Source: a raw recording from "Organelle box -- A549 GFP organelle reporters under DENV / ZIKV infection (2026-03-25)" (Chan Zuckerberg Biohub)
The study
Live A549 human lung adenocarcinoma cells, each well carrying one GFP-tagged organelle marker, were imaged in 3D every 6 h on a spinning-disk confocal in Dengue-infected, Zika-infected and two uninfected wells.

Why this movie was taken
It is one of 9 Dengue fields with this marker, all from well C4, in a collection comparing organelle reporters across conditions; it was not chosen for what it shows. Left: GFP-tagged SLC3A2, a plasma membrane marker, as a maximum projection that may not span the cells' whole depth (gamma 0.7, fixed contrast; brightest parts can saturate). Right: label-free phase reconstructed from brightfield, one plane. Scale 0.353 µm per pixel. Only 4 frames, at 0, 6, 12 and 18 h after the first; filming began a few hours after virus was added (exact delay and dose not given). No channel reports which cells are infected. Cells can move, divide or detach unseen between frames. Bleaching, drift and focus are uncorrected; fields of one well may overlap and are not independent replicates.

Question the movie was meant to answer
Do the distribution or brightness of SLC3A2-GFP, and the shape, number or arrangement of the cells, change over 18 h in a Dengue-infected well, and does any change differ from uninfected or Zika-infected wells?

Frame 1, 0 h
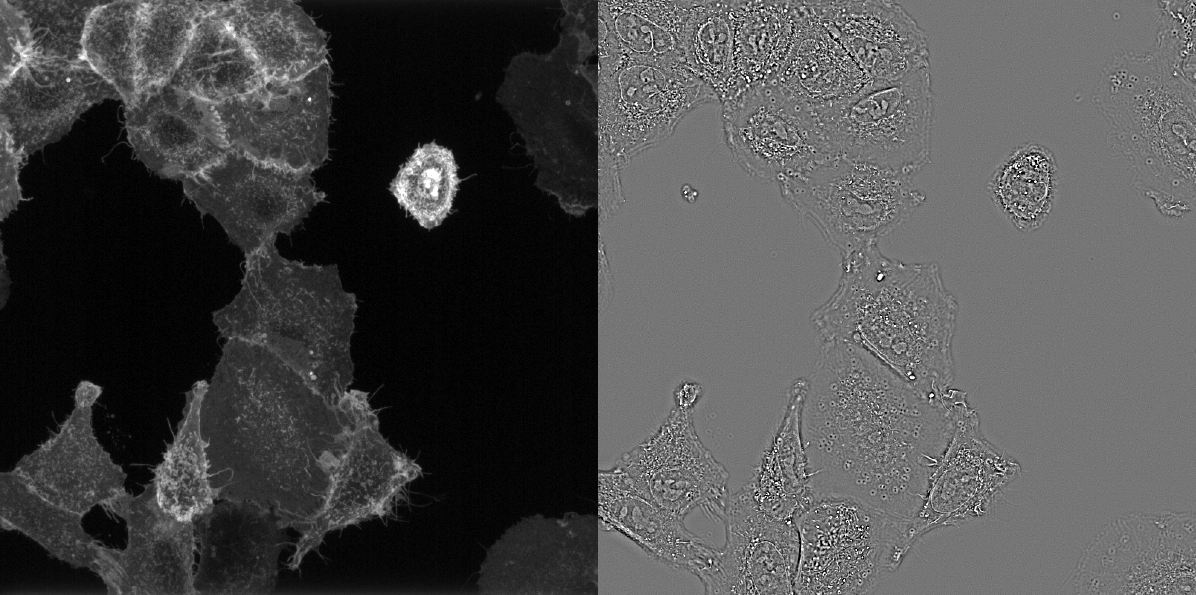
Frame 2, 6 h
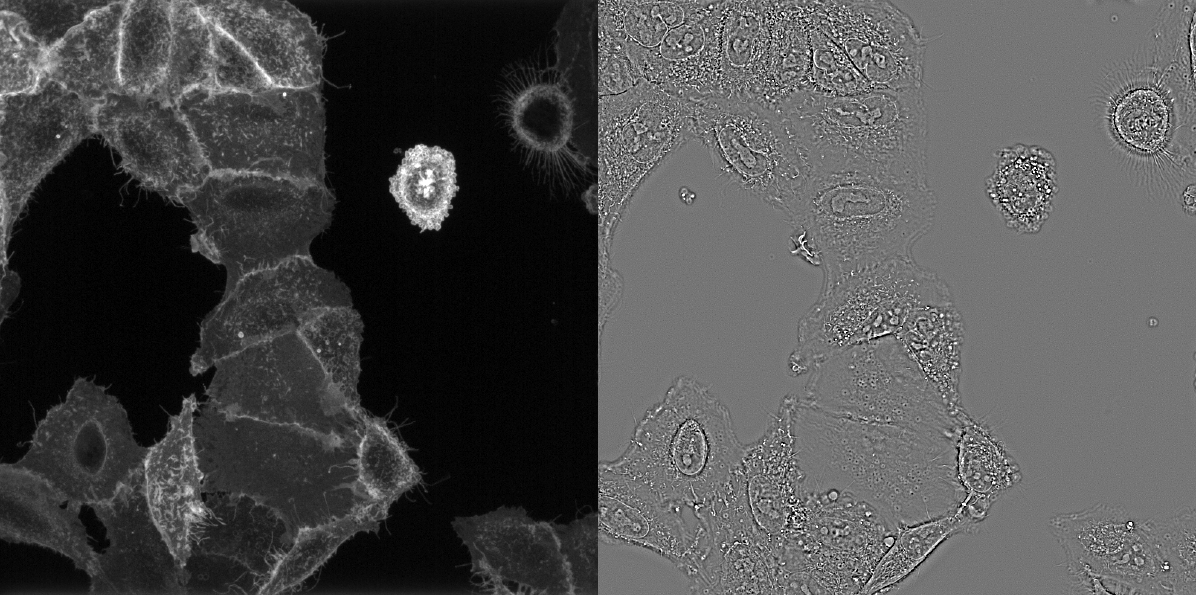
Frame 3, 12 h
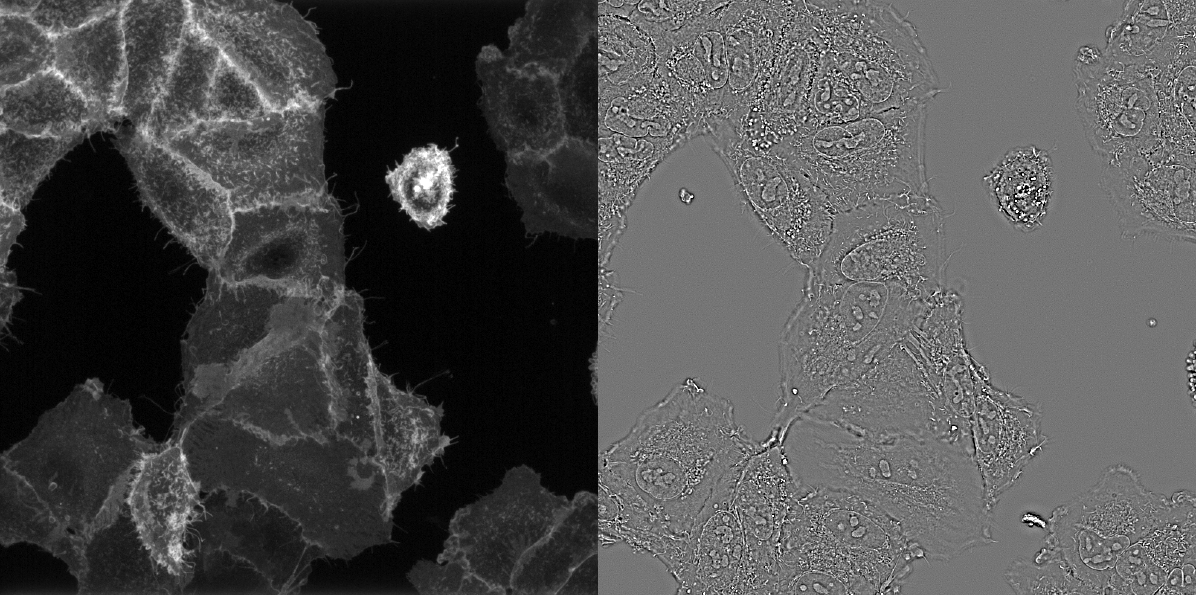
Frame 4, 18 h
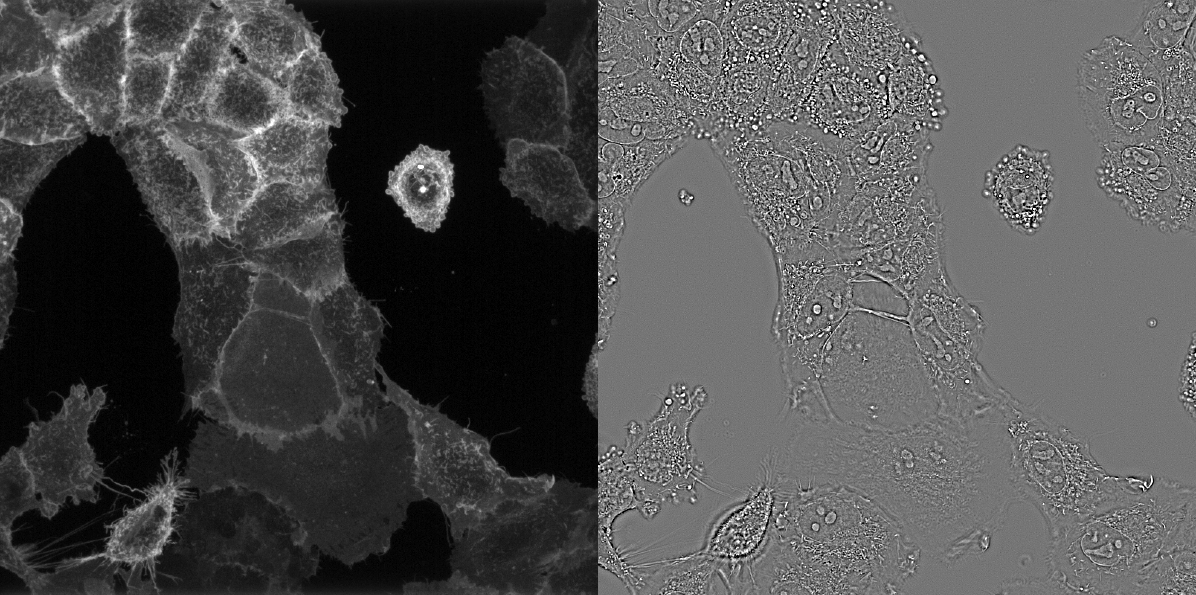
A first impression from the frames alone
A smooth, apparently nucleus-free membrane compartment rounds up between bridge cells. SLC3A2 borders outline a wedge-shaped sheet at 6 h. It is partly covered by overlapping lamellae at 12 h and becomes a large, convex compartment at 18 h, with a second small one beside it. Inside, SLC3A2 is even and almost free of ridges, and phase shows little granularity and no clear nucleus, while cells around it keep ridges and granules. Some borders are sharply refractile in phase. Inference: it could be the lamella of a cell whose body lies elsewhere, the giant thin cell seen through a ring of overlying neighbours, a thin cell whose nucleus is out of plane, or an anucleate fragment left by a cell pulled in two. Its outward-curved border as it enlarges argues against a gap closing like a purse string. Identity across 6 h gaps is not certain.

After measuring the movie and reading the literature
Smooth "empty" compartment is probably a flat cell
A smooth, apparently empty membrane-bounded patch between lung cells is more likely one very flat ordinary cell than a fragment without a nucleus, but these images cannot show where its nucleus is.

A549 cells spread to very different thicknesses, and this bridge contains one very thin giant cell. Beside it the first reader saw a smooth membrane-bounded wedge at 6 h that became a large rounded compartment at 18 h. This is one example in one movie, and none of the five other movies opened shows another. The tests that would decide what it is, a DNA signal or the z-stack, cannot be run here.

The outlines are there. By hand outline the wedge covers about 1190 µm2 and the compartment about 1420 µm2; overlapping membrane hides part of it at 12 h, so much of the apparent growth is uncovering.

The smoothness is real but ordinary. The ridge index is 0.102 against 0.213-0.265 in two neighbours, yet the nucleated giant cell has 0.081. Smooth flat membrane occurs in both uninfected movies opened, so nothing here points to infection.

The missing nucleus is untested. At 0 and 6 h phase does not show the giant cell's nucleus either, though its nucleoli appear at 12 and 18 h. At 18 h four blobs like those nucleoli cluster at the compartment's upper left, and none of 109 smooth boxes elsewhere held four, though that box was chosen after seeing them. At 12 h three blobs lie under the overlap band. Against this, no nuclear envelope is visible, overlapping membrane may put the blobs in a neighbour, granules can look alike, and all six other flat-cell views zoomed show a nucleus or nucleoli, one faintly.

Brightness adds where sheets overlap: four of four measurable patches reach 0.89-1.03 of the sum. The compartment reaches only 0.66, so it looks one sheet thick. That fits a separate cell, but equally the giant cell seen through a ring of neighbours, because the step across the lower border cannot be told from zero at 6 or 18 h and is reversed in a disturbed fit at 12 h.

A very flat ordinary cell is the best reading (about 55%); a neighbour's lamella or the giant seen through a ring are about 15% each, an anucleate fragment about 8%. Its origin is unknown. A maximum projection and one phase plane can hide a nucleus and cannot order the layers, so they could have produced the 'empty' look, and four frames leave identity unproven.

No paper accompanies the record and none was found. The nearest paper opened, PMC8784505, describes migrating MDCK cells reaching beneath neighbours. What is left as new is one unexplained shape.

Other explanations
1. Lamella of a neighbour whose nucleus lies outside the border (about 15%). For: the candidate nucleoli sit at the border; nucleus-free lamellae seen. Against: bright border all round at 18 h. A lamella lying over the giant is disfavoured by the one-sheet brightness.
2. Giant cell seen through a ring of overlying neighbours (about 15%). For: the step across the lower border is not distinguishable from zero at 18 h (+21, 95% range -2 to 42) or 6 h (+24, -3 to 49); similar granules on both sides at 6 h. One-sheet brightness fits this rival too. Against: without the gradient, brightness is higher inside (254 against 203); it needs a thin separate strip below.
3. Anucleate fragment of a cell pulled in two (about 8%). For: smooth, no clear nucleus in 3 of 3 frames while the giant shows nucleoli in the last 2. Against: blob cluster; large size; no bridge or separation seen, though 6 h gaps could hide it.
4. Other, including infection-related change or a projection effect (about 7%). One example, infected cells unmarked, smooth flat membrane in uninfected wells.

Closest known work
Nearest opened: PMC8784505 (passages), cryptic lamellipodia reaching beneath neighbours in collectively migrating MDCK cells, with cell overlap measured; same kind of overlapping edges, but no smooth closed compartment and not A549. PMC10173786 (passages): lamellipodia-like folds at MDCK junctions, about 800 nm long, much smaller. PMC12341899 (passages): 200 cytoplasts of Amoeba proteus enucleated by micromanipulator still migrate; not spontaneous, not human. PMC5392303 (abstract only): A549 cytoplasts studied under irradiation; not spontaneous fragments in a live sheet. What is left as new: only the single unexplained shape, with no new mechanism shown.

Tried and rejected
Step in brightness across the lower border: too small against its uncertainty at 6 and 18 h; at 12 h it came out reversed (-55, range -87 to -29), against a brighter wedge, in a fit disturbed by the band and ridges. Texture search: finds flat cells in general, not closed compartments, with limits set after seeing this one; the strict limit 0.095 was slightly below the compartment's own centre value 0.102, so it was repeated at 0.105. Blob detection as proof of a nucleus: suggestive only, since granular cells give dozens. Blob detection at 0 and 6 h: failed its positive control, the giant's nucleus. Two overlap patches gave no sum test because one sheet could not be measured alone (0 h patch 740, 12 h ring-shaped patch 355). Searches on spontaneous fragments and A549 overlap gave nothing closer.

